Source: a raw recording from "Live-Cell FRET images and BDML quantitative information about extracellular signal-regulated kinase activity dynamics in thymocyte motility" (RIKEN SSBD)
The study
The authors use two-photon time-lapse imaging of T-lineage cells from Lck-EKAREV-NLS mice, which carry a nuclear FRET biosensor for ERK activity, in lymph node, thymic lobe and thymic slices. In overlay experiments, sorted thymocytes with or without the MEK inhibitor U0126 are seeded onto unlabelled C57BL/6 thymic slices.

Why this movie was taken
It is one of several recordings made to compare motility with and without MEK inhibition; controls were filmed on other dates. Sorted CD8 single-positive thymocytes had U0126 (10 µM, 15 min) before seeding and were imaged within 5 h. The region is medulla according to the paper, but cortex in the archive title. Green is CFP + FRET, magenta red-channel autofluorescence, blue probably collagen second harmonic (channels inferred). Labelled thymocytes are few, smooth green discs about 5-7 µm across, sometimes dim. White or magenta bodies (dendritic cells according to the paper) and green specks or granular clusters are inferred to be host autofluorescence. Colour and brightness do not report ERK activity. Single panel, 145 µm wide; maximum projection of 10 planes 3 µm apart; 40 frames about 32.8 s apart, 0 to 21.4 min. Cells can enter or leave in depth; tissue and focus drift are uncorrected.

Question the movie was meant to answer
Do MEK-inhibitor-treated CD8 thymocytes move within the slice, and if so how fast and along what paths?

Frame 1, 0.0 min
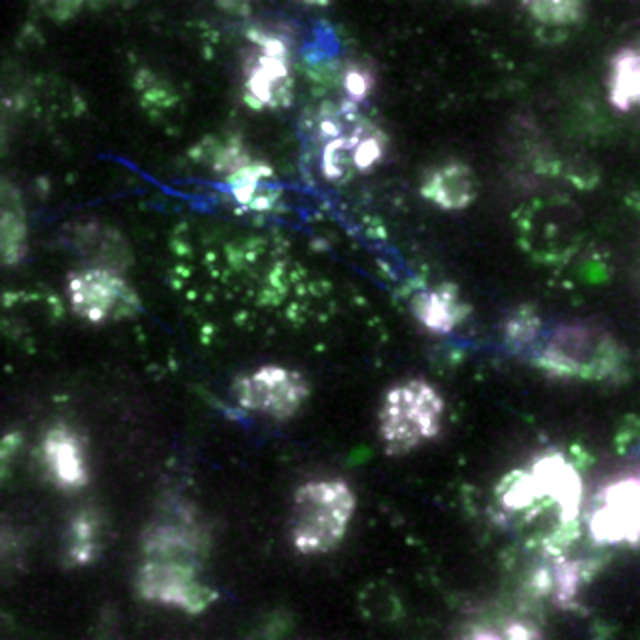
Mature CD8 single-positive thymocytes have been placed on a slice of another mouse's thymus, where they can crawl through living stroma. In the medulla, such cells normally migrate fast by actomyosin-driven amoeboid movement, guided by chemokines such as CCR7 ligands, and pause to sample self-peptide on dendritic and epithelial cells. TCR engagement activates ERK through Ras, Raf and MEK, and chemokine receptors can feed the same pathway. U0126 blocks MEK, so the experiment asks whether these cells still move when ERK activation is suppressed; loss of ERK could release them from contact-induced arrest or weaken their propulsion.

Only two convincing thymocytes are present at the start. One, compact and smooth, lies beside a ring-like granular host cell; the other, slightly elongated, sits in the gap between large granular host bodies. Because the biosensor is nuclear, these shapes show nuclei rather than whole cells, and the elongated one may be squeezed by migration or by its surroundings. The larger autofluorescent bodies are probably dendritic cells or macrophages loaded with granules, and fine, probably collagen, fibres cross the tissue between them, perhaps along a vessel or septum. A single frame cannot show whether either thymocyte is moving.

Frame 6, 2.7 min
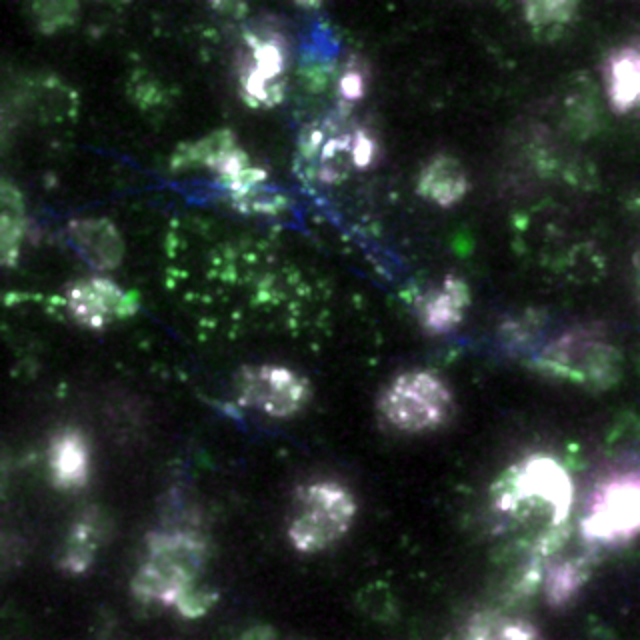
The MEK-inhibited CD8 thymocytes can still crawl. The one beside the ring-like host cell leaves at once, its nucleus advancing about 10 µm in each of the first two intervals, 18-19 µm/min. It then slows to about 4-6 µm per interval, dims while probably passing deeper, and turns to run alongside the fibre-lined tract it had been approaching, before brightening and speeding up again. Its net displacement is about 30 µm in 2.7 min, far more than the surrounding host bodies shift, so tissue drift cannot explain it. This sprint, slowing and turn fit amoeboid migration, in which actomyosin contractility drives the cell and polarity is repeatedly re-oriented. ERK signalling is therefore probably not essential for propulsion, although the frames do not show how completely it is blocked.

The second nucleus disappears from the gap between host bodies. A faint nucleus later moves away on the same side at roughly 7–10 µm per interval, possibly the same cell at another depth. By the end, a probable third thymocyte appears against a granular host cell, but overlap in depth could mimic contact.

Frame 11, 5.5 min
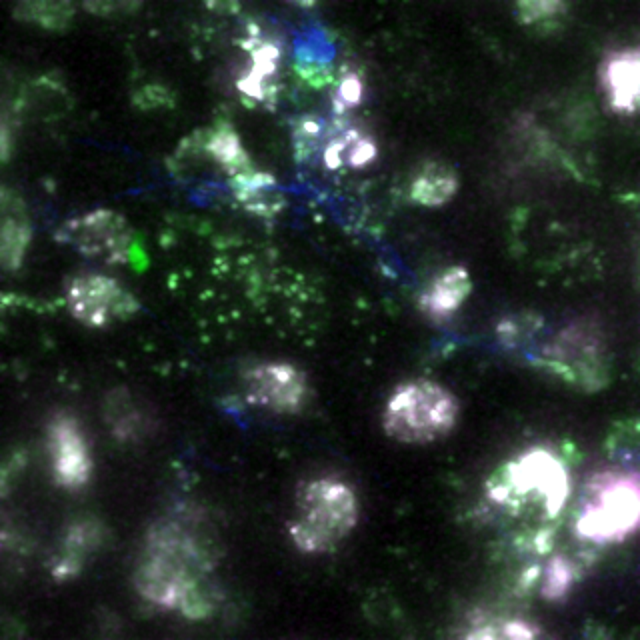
The MEK-inhibited thymocytes show different migratory behaviour in the same tissue. The probable third cell is now clearly a thymocyte: its nucleus separates from the granular host body, advances about 2–4 µm per interval, nearly stops from 3.8 to 4.9 min, then moves another 4 µm or so to the edge of the neighbouring host body. Its net shift is about 10 µm, while the host body it left stays put, so this is slow, intermittent crawling. The nucleus lengthens during the stall, suggesting the cell stays polarised or confined. Pausing between two possible antigen-presenting cells would fit sampling of self-peptide, and so would a physical obstacle; contact is unproven in projection.

The faster thymocyte continues at about 8–10 µm/min, roughly half its initial speed, and reaches the edge of a rounded host cell at 3.8 min. It then vanishes, probably by moving out of the imaged depth or behind that cell. The faint nucleus also slows, shifting only about 1 µm from 3.8 to 4.4 min, then moves 5-6 µm and is lost after 4.9 min. It too alternates pause and advance, and its loss leaves one track to follow.

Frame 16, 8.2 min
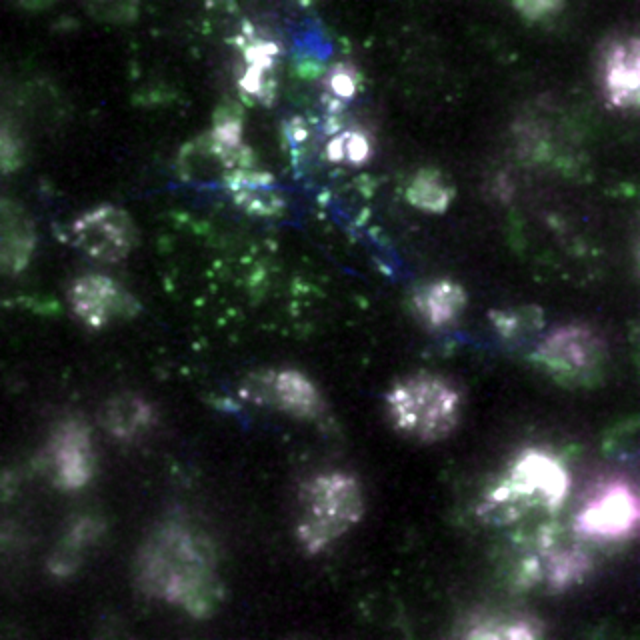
The slow MEK-inhibited thymocyte breaks out of its stall. Its nucleus advances about 10 µm between 5.5 and 6.0 min, close to 18 µm/min, along the neighbouring granular host body and toward the fibres. The host body barely shifts, so this is real migration. The nucleus is wedge-shaped in mid-run, as expected if the cell is squeezing forward, and it is gone by 6.6 min, probably out of the imaged depth. This revises the earlier contrast between a fast and a slow cell: one cell can switch between arrest and sprint. Its pause was therefore brief, which suits either short sampling or a cleared obstacle, and nothing ties the release to ERK loss without controls.

A very faint nucleus-sized signal below the other granular host body moves 6–7 µm from 7.1 to 7.7 min, possibly another thymocyte at the edge of the volume. Meanwhile a rounded host cell lower in the medulla elongates and extends a tapered process, suggesting that the stroma's phagocytes or dendritic cells are alive and motile.

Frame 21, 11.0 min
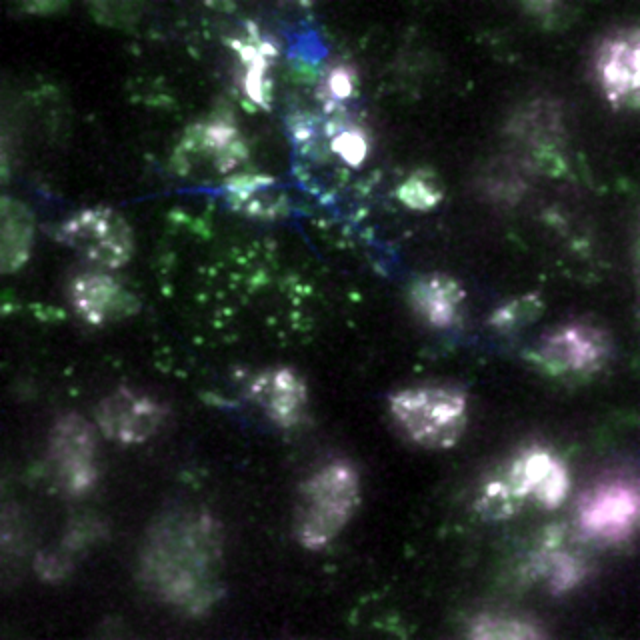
MEK-inhibited thymocytes are glimpsed but cannot be followed far in this interval. A dim, smooth, nucleus-sized disc appears at 8.8 min on the far side of the collagen fibres from the earlier stalled cell, shifts about 4 µm by 9.3 min and is gone by 9.9 min. Another faint signal lies beside the granular host body that the last candidate had approached, moving about 2 µm or less per interval from 9.3 to 10.4 min; it may be the same cell, now nearly arrested, but its identity is uncertain. The host's granule cluster below the fibres keeps nearly the same pattern, so tissue drift or a large focus shift is unlikely to explain these losses. More probably the cells crawl out of the thin imaged volume; at the 10-20 µm/min seen earlier, a cell could cross its depth of about 27 µm in a few minutes.

The resident host cells are active too. The cell that had extended a tapered process draws it in and becomes compact by 11.0 min, while its rounded granular neighbour broadens into an angular shape, mostly after 10.4 min. Both stay roughly in place, so they are probably phagocytes or dendritic cells remodelling their cortical actin to probe their surroundings, although rotation or movement in depth could contribute.

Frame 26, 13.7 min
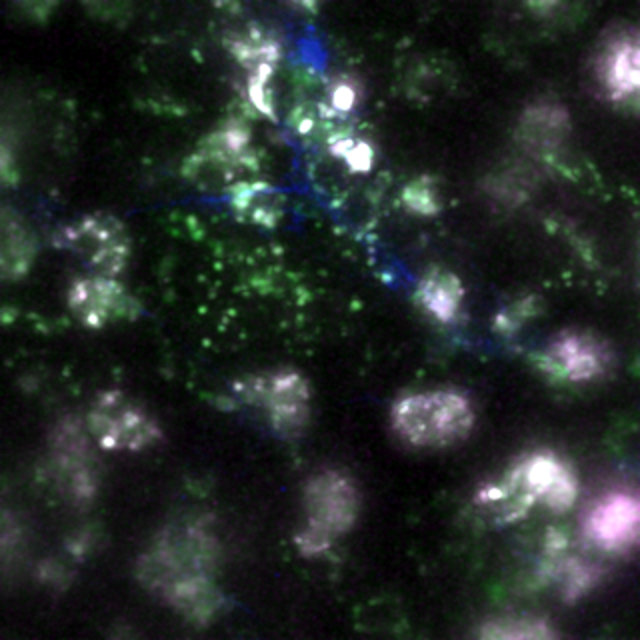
MEK-inhibited thymocytes still cannot be followed here, so the slice gives no new evidence on their speed or paths. One faint, smooth, elongated signal shows beside a host cell at the end of the fibre tract at 11.5 min and is gone in the next frame, and another is just detectable below the bright host cells at 13.7 min. Such glimpses fit cells passing through the edge of the imaged depth, and cannot be read as arrest.

The resident host cells keep remodelling. The granular cell that had become angular smooths into an oval by 12.6 min and goes on lengthening, from about 19 to 21 µm, while narrowing slightly. It does not return to its earlier rounder outline, so this is a sustained shape change, as cortical actin remodelling or rotation of the cell could produce. A very bright host cell nearby comes to show a curved arm reaching its neighbouring granules, clearest from 13.2 min. Another bright body beside the fibres becomes lobed, perhaps a phagocyte rearranging ingested material.

Granules along the probable collagen tract thin out near the junction of the fibres, while one spot farther along brightens. Host vesicles or processes may be moving there, but fibres change visibility too, so a small depth drift probably contributes.

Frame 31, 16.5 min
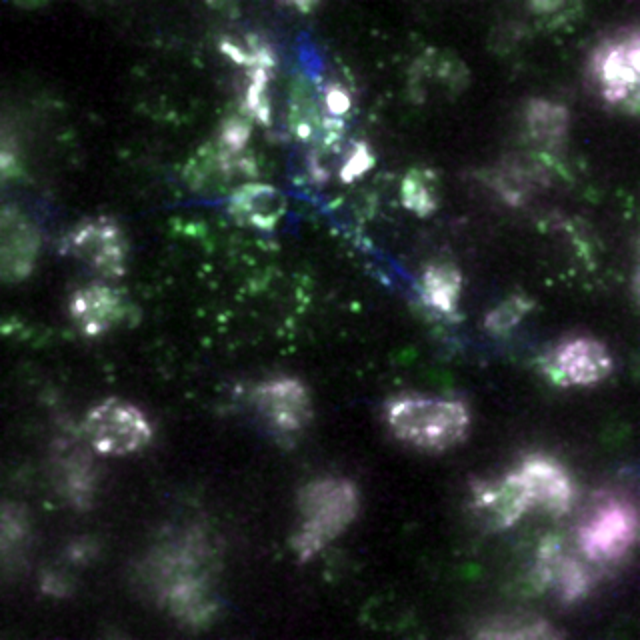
MEK-inhibited CD8 thymocytes probably come back into view. A dim, smooth, nucleus-sized signal lies below the arm-bearing host cell. It creeps only 1-2 µm per interval until 15.9 min, then advances about 5 µm by 16.5 min, near 10 µm/min, while its host neighbours stay put. This suggests another switch from near-arrest to crawling, now late in the recording. Two more faint signals are present above the oval granular host cell by 16.5 min, at least one having appeared by 15.9 min; a similar one shows briefly at that cell's opposite edge at 15.3 min. They are probably thymocytes entering from another depth, but cannot yet be tracked reliably.

Beside the fibre junction, a very bright host body condenses from lobed to wedge-shaped and then lengthens, while a dimmer round body becomes distinct next to it. A phagocyte reshaping around ingested material could do this, as could two overlapping cells sliding apart.

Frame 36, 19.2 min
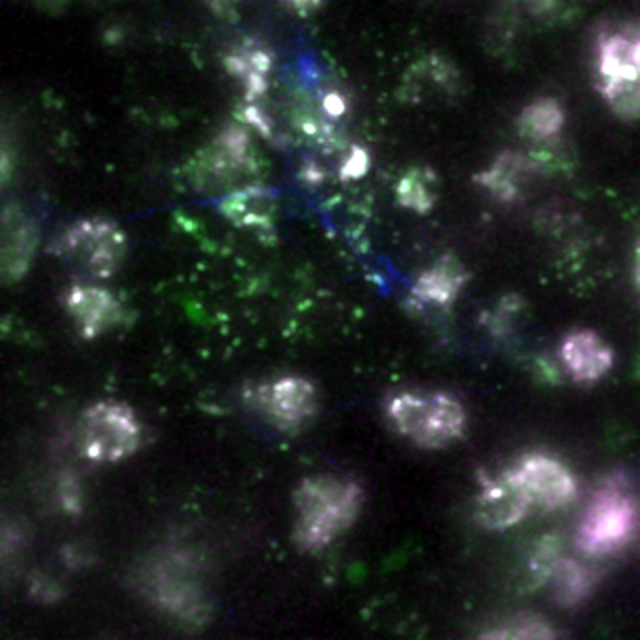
MEK-inhibited CD8 thymocytes are clearly migrating again late in the recording, along three separate paths. The nucleus below the arm-bearing host cell brightens and travels about 26 µm in stop-and-go steps, from roughly 11 µm in the first interval to 2 µm in the slowest, while host bodies stay nearly in place. A second, probably one of the two faint signals above the oval host cell, crosses the granule-rich area from 17.6 min at about 12-16 µm per interval (22-29 µm/min), dim in mid-run and bright on arrival, as expected if it changes depth. A third becomes visible beside the oval host cell at 18.1 min, accelerates to about 25 µm/min, and ends elongated next to the first; it could be the other faint signal after passing that host cell. Their meeting need not be contact.

These divergent directions rule out shared drift and suggest each cell sets its own polarity. The sprints exceed the 12-16 µm/min reported for post-selection thymocytes (PMC4528182), but single steps are not mean speeds. Fast actomyosin-driven crawling evidently persists after U0126 treatment, although pathway inhibition is not measured here and controls are needed to judge any change in speed.

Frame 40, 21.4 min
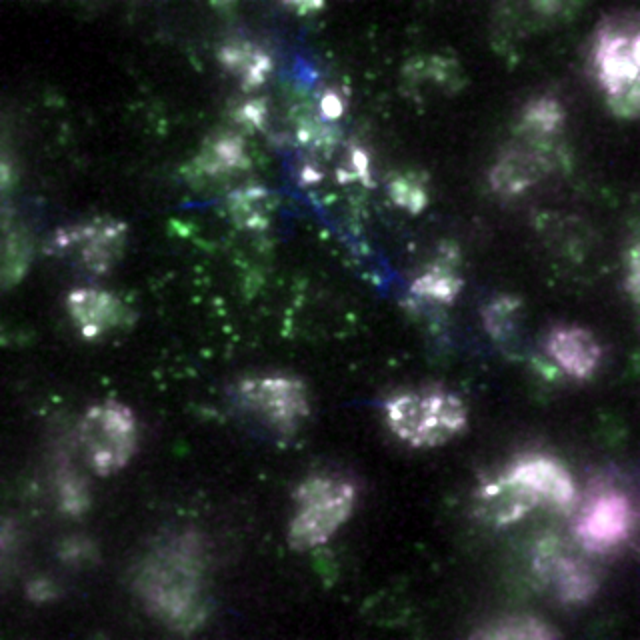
MEK-inhibited CD8 thymocytes are still migrating when the recording ends, with pace and direction differing between neighbours. The one in the granule-rich area moves about 6-9 µm per interval toward the granular host cells, elongating on approach. It skirts one of them, probably reappears some 16 µm away in the gap between two by 20.9 min (near 30 µm/min if it is the same cell), and is gone by 21.4 min, probably into another depth. Of the pair below the angular host cell, the elongated one is lost by 19.8 min. The other slows to roughly 1-4 µm per interval and comes to lie irregularly shaped against that host cell, which could reflect antigen sampling or confinement. A small, dim, probable thymocyte appears elsewhere by 20.9 min and moves only 2-3 µm.

The host cells keep reshaping, and the very bright phagocyte-like body beside the fibres becomes lobed again.

Overall, the treated cells alternate between sprints, turns and pauses along separate paths. Whether MEK inhibition changed their speed or pausing cannot be judged without controls, and frequent losses in depth leave the tracks short.

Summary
CD8 single-positive thymocytes crawl through thymic stroma by actomyosin-driven amoeboid movement, normally pausing to sample self-peptide. After U0126 treatment they still crawled, switching between sprints, turns and pauses. From 0 to 2.7 min one nucleus left a ring-like host cell at up to 19 µm/min, slowed and turned, and was lost after about 3.8 min. Another crept about 10 µm and stalled beside granular host cells, then sprinted near 18 µm/min at 5.5-6.0 min before disappearing. From about 8 to 13.7 min only fleeting, faint nuclei appeared, too briefly to follow, most likely because cells were at or beyond the edge of the imaged depth. Dim nuclei returned, and by 16.5-19.2 min three moved along separate paths at up to 25-29 µm/min. At 21.4 min one lay almost still against a host cell. Throughout, resident granular cells, probably dendritic cells or macrophages, stayed roughly in place while changing shape, suggesting living, active stroma.

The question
Partly answered. Treated CD8 thymocytes clearly move: displacements at 0-2.7, 5.5-6.0 and 16.5-20.9 min far exceed the roughly 1 µm drift of the tissue, and neighbours take different directions. Single steps range from about 1 to 30 µm/min, with sprints, turns and stop-and-go paths skirting host bodies. These are projected nuclear displacements, so movement in depth is missed, and few, short tracks with uncertain identities give no reliable mean speed or path straightness. ERK inhibition is not measured here and no control was filmed alongside, so the movie shows motility after MEK-inhibitor treatment, not whether the inhibitor altered it.

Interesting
1. Thymocytes slow or stall beside granular host cells (3.8-4.9 and 19.2-21.4 min), and one then sprinted away. This could be brief antigen sampling or physical confinement; thymocytes meeting a strong cognate ligand instead stay slow for hours (PMC3660248). The pauses are clear; contact is uncertain. Test: label dendritic cells, track in 3D, and compare pauses on MHC-I-deficient slices, with and without U0126.

2. A granular host cell became angular by 11.0 min, was a smooth oval by 12.6 min and stayed longer than before, about 21 instead of 18 µm, while others grew or withdrew processes. This could be cortical actin remodelling during surveillance or debris handling. Shape change is fairly sure; cell identity and cause are not, since rotation could contribute. Test: CD11c and macrophage reporters with Lifeact, plus slices without added thymocytes.

3. Nuclei lengthened during a stall and became wedge-shaped during a sprint, perhaps because tight gaps deform the nucleus and limit speed. Confidence is low, as projection and motion blur matter. Test: add a membrane label, image faster in 3D, and perturb myosin II or nuclear stiffness.

